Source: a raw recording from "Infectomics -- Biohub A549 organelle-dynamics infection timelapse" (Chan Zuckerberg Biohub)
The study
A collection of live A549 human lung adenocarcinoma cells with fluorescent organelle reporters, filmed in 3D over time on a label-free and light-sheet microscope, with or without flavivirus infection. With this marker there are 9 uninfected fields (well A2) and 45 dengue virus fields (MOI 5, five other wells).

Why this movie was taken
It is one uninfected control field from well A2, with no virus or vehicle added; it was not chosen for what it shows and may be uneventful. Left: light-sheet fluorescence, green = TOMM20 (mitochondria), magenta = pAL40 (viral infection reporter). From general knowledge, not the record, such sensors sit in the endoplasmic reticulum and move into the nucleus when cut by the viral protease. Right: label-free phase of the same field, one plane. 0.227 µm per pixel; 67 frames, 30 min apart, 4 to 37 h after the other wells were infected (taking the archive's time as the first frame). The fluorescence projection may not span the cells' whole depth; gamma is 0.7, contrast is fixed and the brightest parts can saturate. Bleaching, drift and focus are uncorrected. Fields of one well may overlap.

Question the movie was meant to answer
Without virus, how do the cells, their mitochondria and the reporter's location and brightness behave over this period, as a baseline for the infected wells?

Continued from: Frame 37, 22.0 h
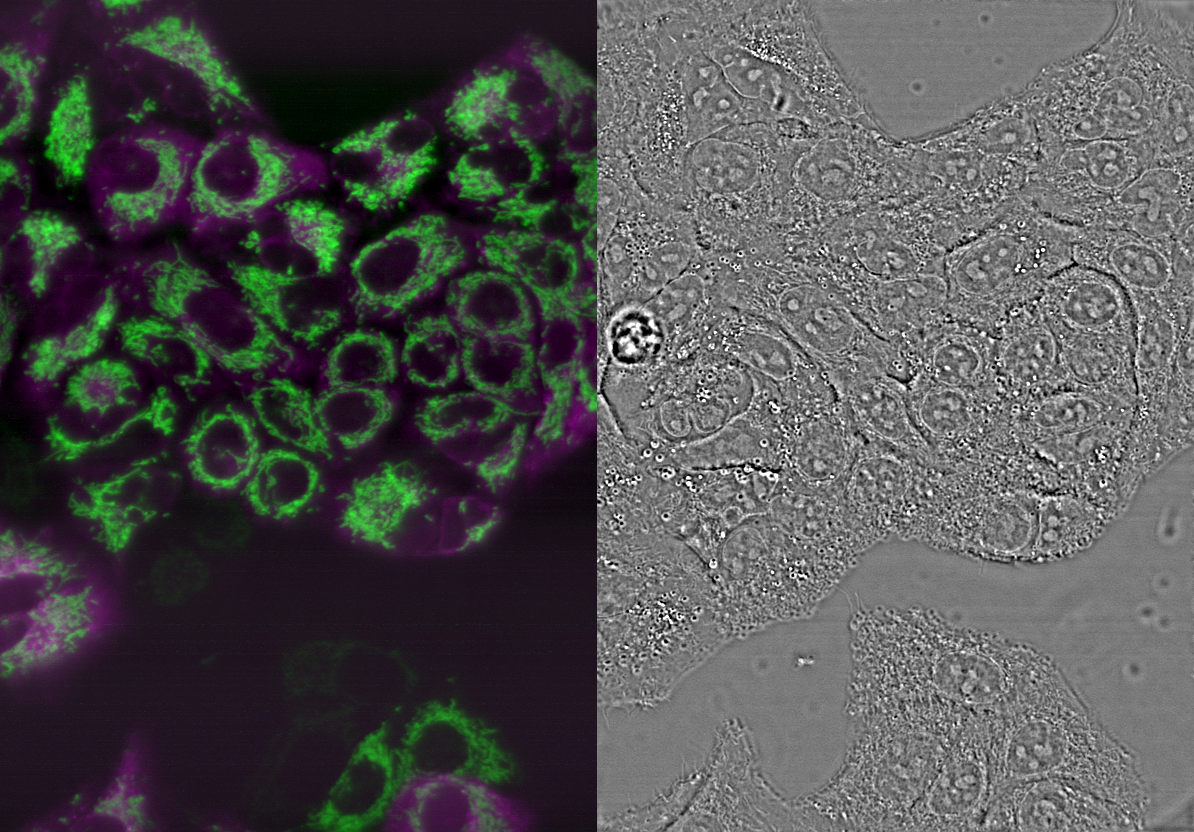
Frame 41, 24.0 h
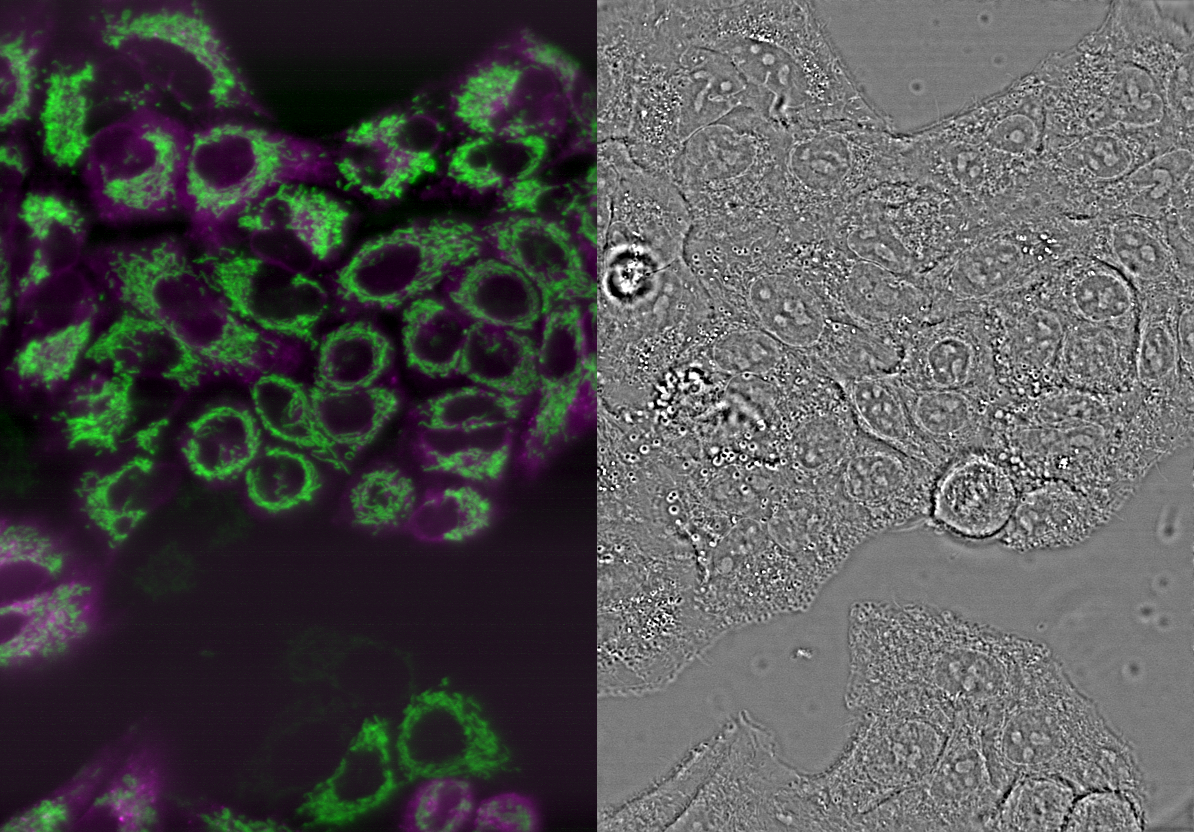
Division resumes, ending the apparent lull. The reporter-bright cell of the small island is still flat at 22.5 h, a refractile sphere at 23.0 h and two adjoining daughters at 23.5 h. By 24.0 h both are less sharply rounded, with TOMM20 and reporter still mixed, so high reporter expression does not prevent mitosis.

The lower-margin cell with the dense mitochondrial mass is probably in mitosis too. Its network opens into a cap beside the nucleus at 23.0 h, so the packing was not a simple step toward rounding. At 23.5 and 24.0 h the cell is spherical with short mitochondria, and no division is visible yet.

The left-hand cell with the lobed nucleus is probably dying. At 23.0 h its lobes, smooth outline and mitochondrial ring are intact. At 23.5 h refractile granules replace them and TOMM20 and reporter collapse into one compact clump, which is no longer distinct at 24.0 h, while neighbours' mitochondria move into the space. So fast a collapse fits apoptosis, though the pathway is not shown. An abnormal nucleus may have predisposed the cell to die, but one case cannot establish that. The earlier dead body keeps drifting, uncleared.

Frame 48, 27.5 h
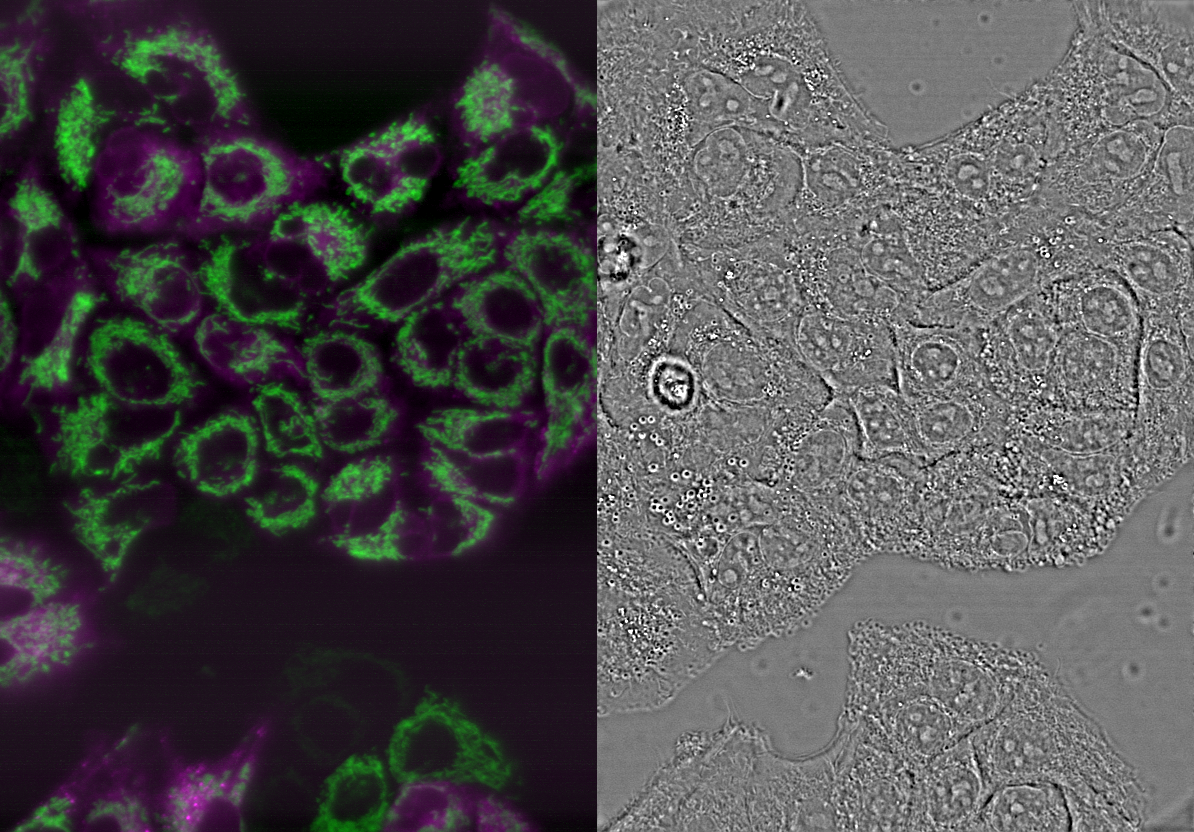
Proliferation stays brisk, with three divisions completed. The spherical lower-margin cell has two mitochondria-bearing daughters by 24.5 h, confirming mitosis, and they are flat by 25.0 h. In the small island, a cell with barely detectable TOMM20 rounds at 24.5 h, splits by 25.0 h and has respread by 26.0 h, again a division that only phase reveals clearly.

Deep in the sheet, the cell with long threads is flat at 25.0 h and a refractile spindle at 26.0 h, its shorter mitochondria and reporter mixed around a dark centre, probably the chromosomes. It has split by 26.5 h, and the daughters' mitochondria regather beside their nuclei by 27.5 h. Their reporter overlaps mitochondria, with no clear nuclear accumulation.

The left-hand granules condense into a compact body by 25.5 h that persists, confirming that the cell with the lobed nucleus was lost rather than rearranged. No distinct TOMM20 signal accompanies it, so the remnant has lost its mitochondrial label or lies above the imaged depth.

The reporter-rich cell and small island spread together, narrowing the open wedge between them; its reporter brightens in puncta, so local brightening does not require virus.

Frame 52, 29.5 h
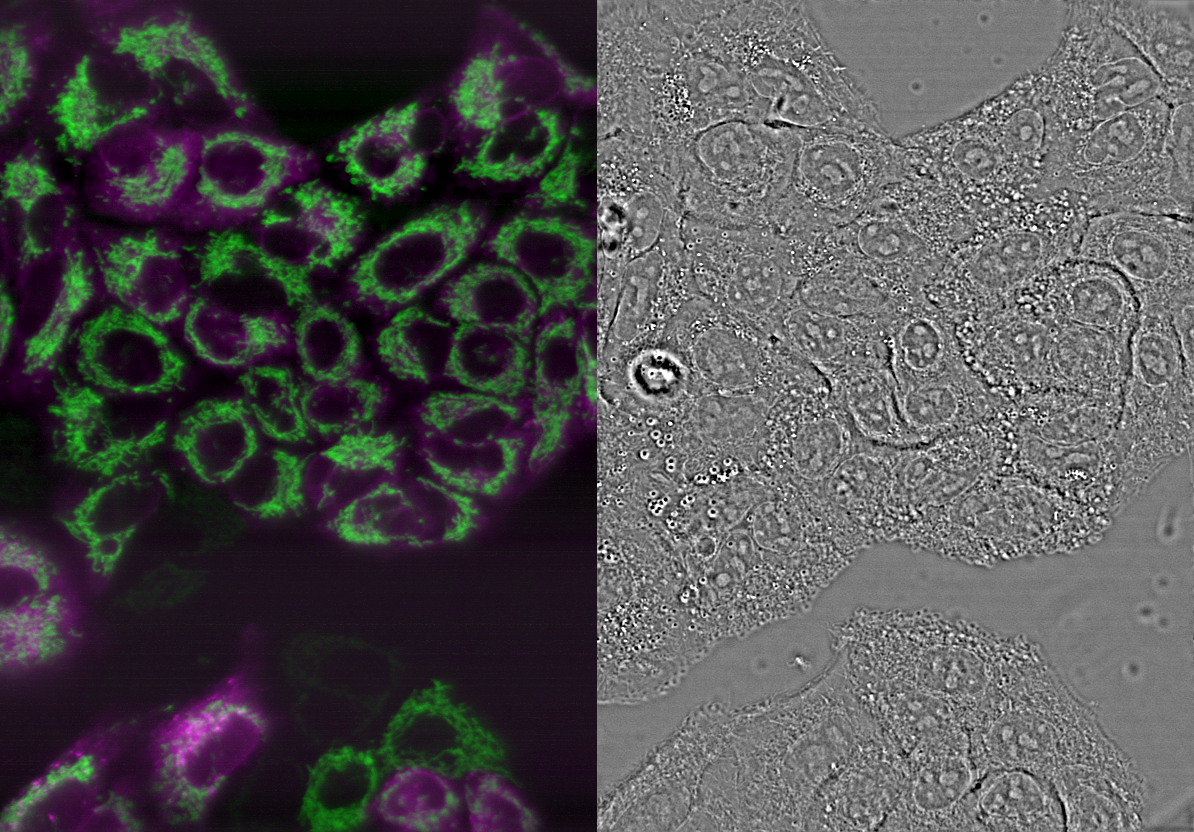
The reporter-rich cell and the small island are closing the space between them by spreading, while division pauses again: no living cell rounds between 27.5 and 29.5 h. Their shared margin is deeply concave at 28.0 h, mostly filled by 28.5 h and nearly straight by 29.0 h. Lamellipodial advance is likely, perhaps with contraction along the concave edge. The reporter-rich cell's body also advances, with its bright puncta and mitochondria crowded toward the leading side and a nuclear gap emerging behind them, so repositioning may explain some of its apparent brightening.

Deep in the sheet, a mitochondrial network below and beside one nucleus regroups above it over two hours without breaking up, probably through transport along microtubules plus nuclear movement.

The island's reporter-bright daughters have mitochondrial rings again and flat, nucleolated nuclei. Diffuse reporter overlies those nuclei, probably from ER, though trapping during mitosis is possible. No sheet nucleus progressively accumulates reporter, and both dead bodies remain uncleared.

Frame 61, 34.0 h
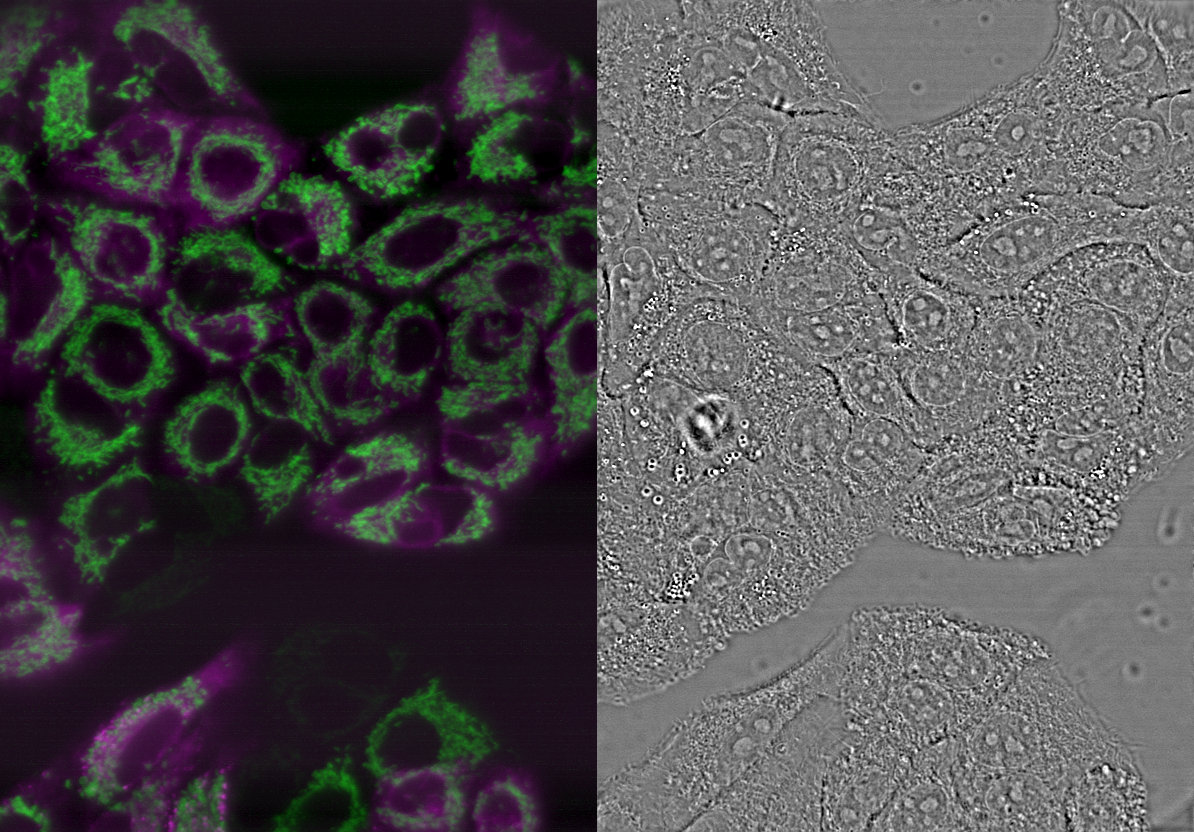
Division remains paused: no living cell becomes a full mitotic sphere between 29.5 and 34.0 h, although a very fast mitosis could fall within one half-hour gap. Crowding may slow the cycle here, but free substrate remains, about a sixth of the field, so this is a guess. One reporter-bright daughter at the island's edge does thicken, with a raised, granular margin from about 31.5 h, but keeps its nucleus and mitochondrial ring and has not divided by 34.0 h, so partial contraction alone need not mean mitosis or death.

Interphase remodelling continues. Deep in the sheet, a network that partly overlay one nucleus draws back into a crescent around a clear gap by 32.5 h. Near the upper margin, the cell with two nuclei still shares one mitochondrial mass between them. It has done so since the hours after the local division around 9 h, and phase shows no border between the nuclei, so it is very probably binucleate, which suggests incomplete cytokinesis or abnormal nuclear reassembly. Its mitochondria and a neighbour's look coarse and dotted, so short mitochondria also occur without virus or rounding.

The reporter-rich cell elongates toward the junction between sheet and island. Its brightest reporter peaks between 29 and 32 h and falls by about a third by 34.0 h while the sheet's stays steady, so general bleaching is unlikely; the cell's changing shape or depth could contribute. Diffuse reporter over several sheet nuclei persists without clear increase.

One dead body is lost at the field's left edge; the other drifts over the sheet, still uncleared.

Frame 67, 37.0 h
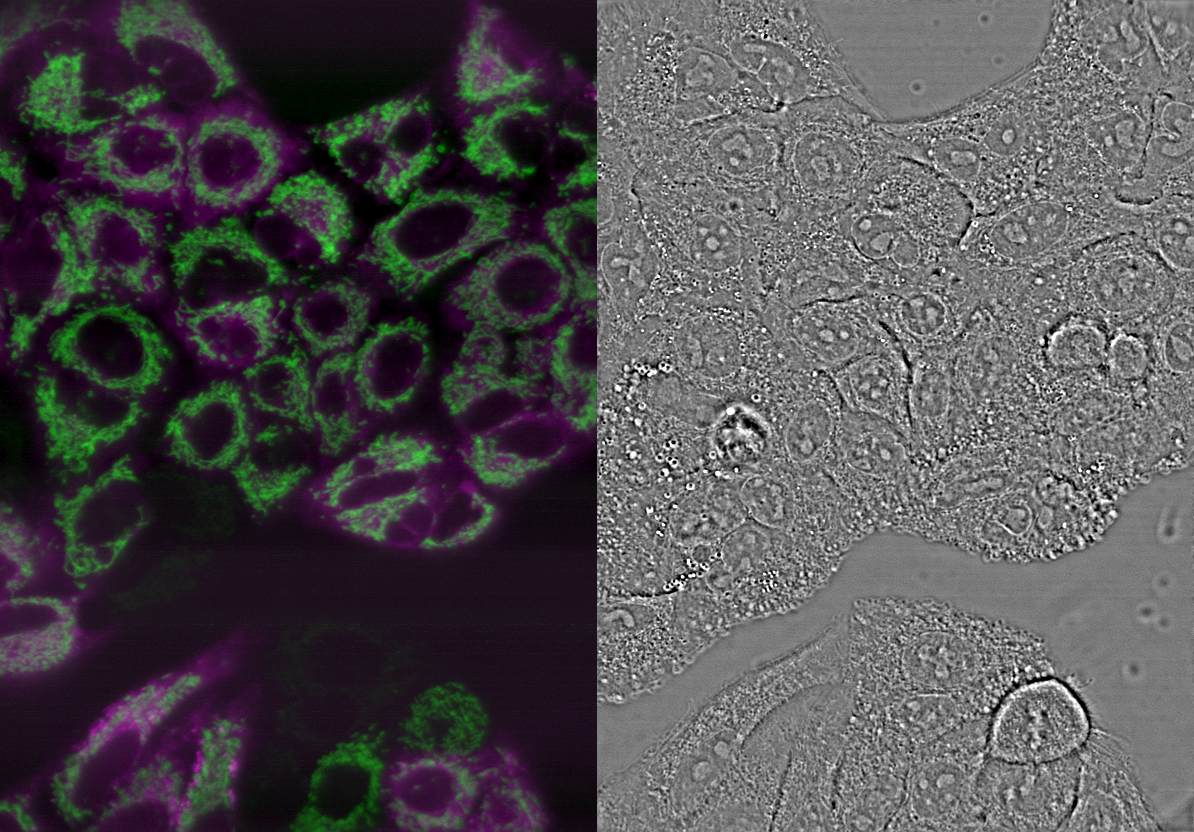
Division resumes after the pause, so the cells can still cycle at the end of the baseline despite crowding. A cell in the right half of the large sheet is flat at 35.5 h, round at 36.0 and 36.5 h, and two refractile daughters at 37.0 h, each with short, dim mitochondria. In the small island, a flat cell becomes a large sphere between 36.5 and 37.0 h, its shorter mitochondria around a dark centre. Phase shows a narrow band across it, probably chromosomes on a metaphase plate, although the movie ends before division. A cell mostly beyond the left border also shows a rounded edge with fibres at 35.5 h that is gone by 36.0 h, possibly a mitosis out of view.

The probable binucleate cell and its neighbour keep coarse, dotted mitochondria without rounding, so short mitochondria need not signal mitosis or death. The neighbour's nucleus is deeply lobed, with one large lobe and a smaller rounded one persisting from 34.5 h, perhaps after an earlier faulty division.

The reporter-rich cell elongates and exposes a clearer nuclear gap. Diffuse reporter still overlies some nuclei without clear accumulation, so in infected wells a sustained rise would be more informative than a single-frame signal. The remaining dead body stays uncleared.

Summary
These uninfected A549 cells behave as a proliferating epithelial sheet and island that also move, remodel and occasionally lose a cell. Mitosis drives the largest mitochondrial changes: flat cells round up, TOMM20 marks shorter mitochondria scattered through the cell and mixed with reporter, and the daughters respread and rebuild perinuclear networks, usually within one to two hours. Drp1 fission followed by fusion is the probable mechanism, known from other cells (PMC8595210). About 16 divisions were completed in view: 11 by 18.5 h, four between 23.5 and 26.5 h, and one at 37.0 h, with another island cell apparently in metaphase. A few further cells rounded at the field's borders and could not be followed. In interphase, networks shift between rings, crescents and clumps, usually without wholesale fragmentation. Open substrate fell from about 34% to 15% of the field. The sheet's internal gap shrank from roughly 165 µm² at 9.5 h to 35 µm² at 12.0 h, reopened to about 80 µm² while a bordering cell rounded, and was a slit by 17.0 h and closed by 19.0 h. The island and reporter-rich cell closed the space between them around 29 h. Two cells probably died, one by 18.0 h and one with a lobed nucleus by 23.5 h; their remnants were not seen to clear.

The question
Largely answered for this field. Without virus, cells stay spread, divide and grow crowded, with two probable deaths. Mitochondria remain mostly perinuclear, fragmenting reversibly in mitosis (8.5, 14.5 and 37.0 h), though a few interphase cells late on carry coarse, dotted mitochondria. The reporter stays mainly cytoplasmic: over nuclear gaps ringed by mitochondria it is typically a third to a half as bright as in the surrounding cytoplasm, with no upward trend, and only one of 326 gap measurements, many of the same cells, slightly exceeded it. In one infected field of the same plate, 95 of 98 gaps did between 10 and 33.5 h. This fits a published ER-anchored dengue sensor, which did not translocate in mock-infected cells (PMC9640912). Diffuse signal over some nuclei is therefore more like overlap than cleavage, but mixing in mitosis and overlying cytoplasm can mimic entry in single frames. Expression is very unequal, and one cell's brightest reporter roughly doubled from 22 h to a peak at 29 to 32 h, then fell by about a third. TOMM20 over the cells roughly halved by 37.0 h and fell similarly in two other control fields and more slightly or strongly by field, so bleaching is likely, although focus and thickness are uncorrected. A single projected field cannot exclude low-level nuclear entry or set false-positive rates.

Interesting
1. Divisions come in bursts and become rarer although cells become more numerous. None was completed in view between 26.5 and 37.0 h. Crowding may slow the cycle, or relatives may divide in partial synchrony. The pattern is moderately sure, the cause unsure with one field. Lineage tracking with a FUCCI cycle reporter across seeding densities would separate these.

2. Abnormal nuclei arise without virus. A daughter region of the 8.5 to 9.0 h division shows two nuclei sharing one mitochondrial network from about 12 h to the end, very probably a binucleate cell, and a neighbour's nucleus is deeply lobed from 34.5 h. Incomplete cytokinesis or mis-segregation could explain them, and such nuclei could complicate nuclear-reporter scoring. Confidence is moderate for the nuclei and low for the cause. A histone label plus a membrane marker, tracked back to the preceding mitosis, would decide.

3. The second death struck a cell with a multilobed nucleus (visible from about 13.5 to 23.0 h) that had held an intact mitochondrial ring until the frame before. A faulty mitosis may have predisposed it to die, yet the probable binucleate cell survived, so this is a low-confidence guess from one case. A histone label with a caspase reporter, comparing the fates of lobed and normal nuclei across fields, would test it.

